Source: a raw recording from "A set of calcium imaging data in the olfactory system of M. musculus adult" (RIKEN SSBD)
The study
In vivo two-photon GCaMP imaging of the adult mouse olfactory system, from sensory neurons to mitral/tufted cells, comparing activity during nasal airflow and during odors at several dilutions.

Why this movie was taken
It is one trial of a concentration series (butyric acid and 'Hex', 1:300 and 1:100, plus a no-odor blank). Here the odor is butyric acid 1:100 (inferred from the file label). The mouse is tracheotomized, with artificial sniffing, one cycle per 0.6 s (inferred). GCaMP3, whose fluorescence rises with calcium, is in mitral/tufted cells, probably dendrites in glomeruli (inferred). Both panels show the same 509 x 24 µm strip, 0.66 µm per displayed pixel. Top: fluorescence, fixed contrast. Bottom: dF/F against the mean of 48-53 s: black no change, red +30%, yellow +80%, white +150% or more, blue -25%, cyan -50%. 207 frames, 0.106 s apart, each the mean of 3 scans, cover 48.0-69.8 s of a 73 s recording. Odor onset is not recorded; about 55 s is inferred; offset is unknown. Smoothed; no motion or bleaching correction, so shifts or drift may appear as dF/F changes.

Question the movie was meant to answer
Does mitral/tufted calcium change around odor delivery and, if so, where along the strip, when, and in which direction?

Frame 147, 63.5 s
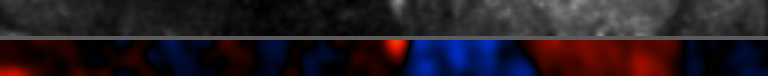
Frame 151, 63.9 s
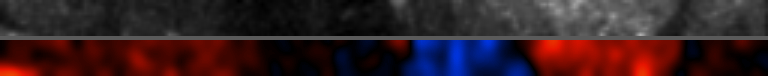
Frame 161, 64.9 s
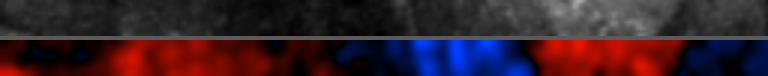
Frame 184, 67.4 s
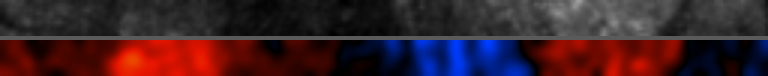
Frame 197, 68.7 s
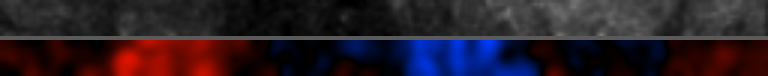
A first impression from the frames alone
Two similarly excited territories show opposite after-effects. Seen: the first segment and fibres begin within 0.1 s, pulse with the same sniffs and stop together near 61.9 s. Afterwards the fibres fall to about -15%, while the segment rises from a broad, weak increase at 63.9 s to a plateau of about 25-29% with glomerular borders by 67-68 s, about 2-6 s after the inferred odor end. A small area near its outer border leads this rise from 64.2 s. The divergence argues against one global cause such as bleaching, fading arousal or simple calcium clearance. Inference: the glomeruli may differ in local inhibition, rebound or retention of odorant; a tilt of the imaged plane could also raise one and lower the other.

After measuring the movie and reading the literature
After a smell, two active zones diverge
In both butyric acid trials from one mouse, two olfactory bulb zones that had responded together parted ways after the odor: one went dark and nearly lost the breathing rhythm, while the other brightened again within seconds with weakened rhythm.

What could not be tested comes first: these files hold no depth stack, sensory-axon signal, airflow trace or same-dose repeat, so the cause is open.

During butyric acid 1:100 two territories, a segment near the left end and a streaky zone near the middle, switch on in the same frame and fall together near 62 s. Then they part. The streaky zone sinks below its starting level and stays there. The segment returns almost to baseline, then climbs from about 63.5 s to a plateau at 66-68 s. The divergence is seen in 2 of 2 butyric acid trials and 0 of 3 others, all from one mouse. At 1:300 the segment dips to -15%, then reaches +36% while the streaky zone stays near -25%. The rise is smaller and later there, but one trial per dose is not a dose effect. The reader's border patch is ambiguous: no earlier half-rise at 1:100, but an apparent lead at 1:300.

Could the tissue have moved? At 1:100 it did: the image slid 1.3 um, beginning almost with the segment's rise. Correcting the slide leaves both changes, and 1:300 shows the divergence with almost no slide. Depth drift remains possible. Averaging three scans cannot create slow opposite changes; display black level inflates their size.

The breathing rhythm adds information. After butyric acid the streaky zone almost stops pulsing (15% to 1% at 1:100; 19% to 2% at 1:300), and the segment's pulses shrink to 11% while its mean is high. The bright and left zones keep pulsing, so airflow had not stopped. In blank and 'Hex' trials the segment also drifts upward, to about +56% in one, but its pulses stay large.

Several results limit this. The segment's rhythm is weakened, not lost. Suppression with lost rhythm also occurs in the right zone during 'Hex', so that half may be ordinary. The arc and spot also fall below baseline, and the bright and left zones rise slightly, so it is not a clean two-zone effect. The opposite correlations of mean and rhythm rest on overlapping windows and unequal periods.

My explanation, inferred, is a zone-specific neural after-effect: reduced airflow-following in both zones, plus a slow drive in one from rebound, disinhibition, sensory after-activity or retained odorant. Nothing here separates these.

The nearest paper opened shows tonic, respiration-independent input differing between glomeruli during odor; post-odor excitation and suppression are also known. What remains is their occurrence after odor in two co-excited zones. Patterson 2013 could not be opened and the probable source was not found, so novelty is uncertain.

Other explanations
1. Tilt or focus change, about 10%. For: depth was not measurable, and at 1:100 a 1.3 um shift begins almost with the segment rise; the structure match there falls to 0.68-0.83. Against: the rise does not track the shift (r = 0.12); at 1:300 both signs recur with at most 0.3 px shift; the fiber fall starts slightly before the shift; neighbours keep their rhythm. A pure depth drift at 1:300 is not excluded.
2. Bleaching or blood-volume change, about 3%. Could lower the fibers, cannot readily raise the segment above baseline.
3. Chance slow fluctuation of the segment, about 7%. For: it wanders without butyric acid (blank +20%, 'Hex' 1:300 about +56%), and there are only two trials. Against: those rises keep or enlarge the sniff pulses.
4. Smooth clearance of odorant or calcium alone. Does not fit, since the signal bottoms at about 62.9 s and then climbs for 3-4 s. Delayed release of retained odorant remains possible.
5. Neural alternatives not separated: rebound, release from inhibition, sensory after-activity, different tufted/mitral composition.

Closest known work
Nearest opened: PMC8059884 (passages). Same: tonic glutamate input without respiratory coupling, differing between glomeruli, and suppression matched by lower glutamate. Differs: during odor. Left as new: the same kind of contrast after odor, between two zones that had been excited together.
PMC6662826 (passages): excited and suppressed off-period responses in tufted and mitral cells. Differs: cell-odor counts over 2-4 s, no rhythm.
PMC4219419 (passages): off responses in some mitral cells, none in almost 1000 tufted pairs. Differs: no rhythm, no co-activated glomeruli.
PMC6397952 (passages): M/T cells reporting concentration decrements. Differs: single-sniff scale.
PMC3578271 (passages): transient OFF responses in juxtaglomerular cells. Differs: cell type, brief.
PMC3610170 (passages): apparent offset responses from sniff bursts in awake mice. Differs: artificial sniffing here (inferred).
PMC5960692 (passages): fly off and prolonged responses. Differs: insect.
PMC3761593 (Patterson 2013, 'odor afterimage'): not in the collection, title only; may already contain mixed post-odor signs.

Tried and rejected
Rejected:
- Motion as sole cause: frame registration; shift at 1:100 only, correction changes little. A first registration failed on a software argument, redone in a check.
- Sniff weakened everywhere: left and bright keep their rhythm, right loses about a quarter at 1:100. The same fit finds the rhythm in both zones before odor.
- A high mean alone as the unique sign: 'Hex' 1:300 reaches about +56%.
Measurements against or limiting my reading:
- The segment rhythm is weakened, not abolished: 11.2% against an off-frequency maximum of 5.6%.
- Mean-versus-rhythm correlations (-0.91, -0.87 after butyric acid; +0.78 to +0.93 otherwise) used overlapping windows, only 17 post-odor windows for butyric acid but whole trials for the others, and two opposing trends alone could give the negative values. Supporting only.
- Other zones also change late at 1:100: bright +33% falling to about +9%, left about +10%; the arc and spot fall to -18% and -22%. It is not a clean two-zone effect.
- The arc also falls below baseline in 'Hex' 1:100 (-20 to -24%).
- The left zone loses rhythm during butyric acid (16 to 5%) without a mean change.
- My earlier statement that the patch does not lead was too strong: the 1:300 data favour a lead.
Averaging and excerpting: three-scan means at 0.106 s still give 5-6 samples per sniff and cannot create a slow divergence; blur and out-of-focus light could mix neighbours; black-level subtraction inflates size, not sign; the excerpt ends at 69.8 s, so the duration is unknown. 'Fibers' is an appearance, not an identified structure.

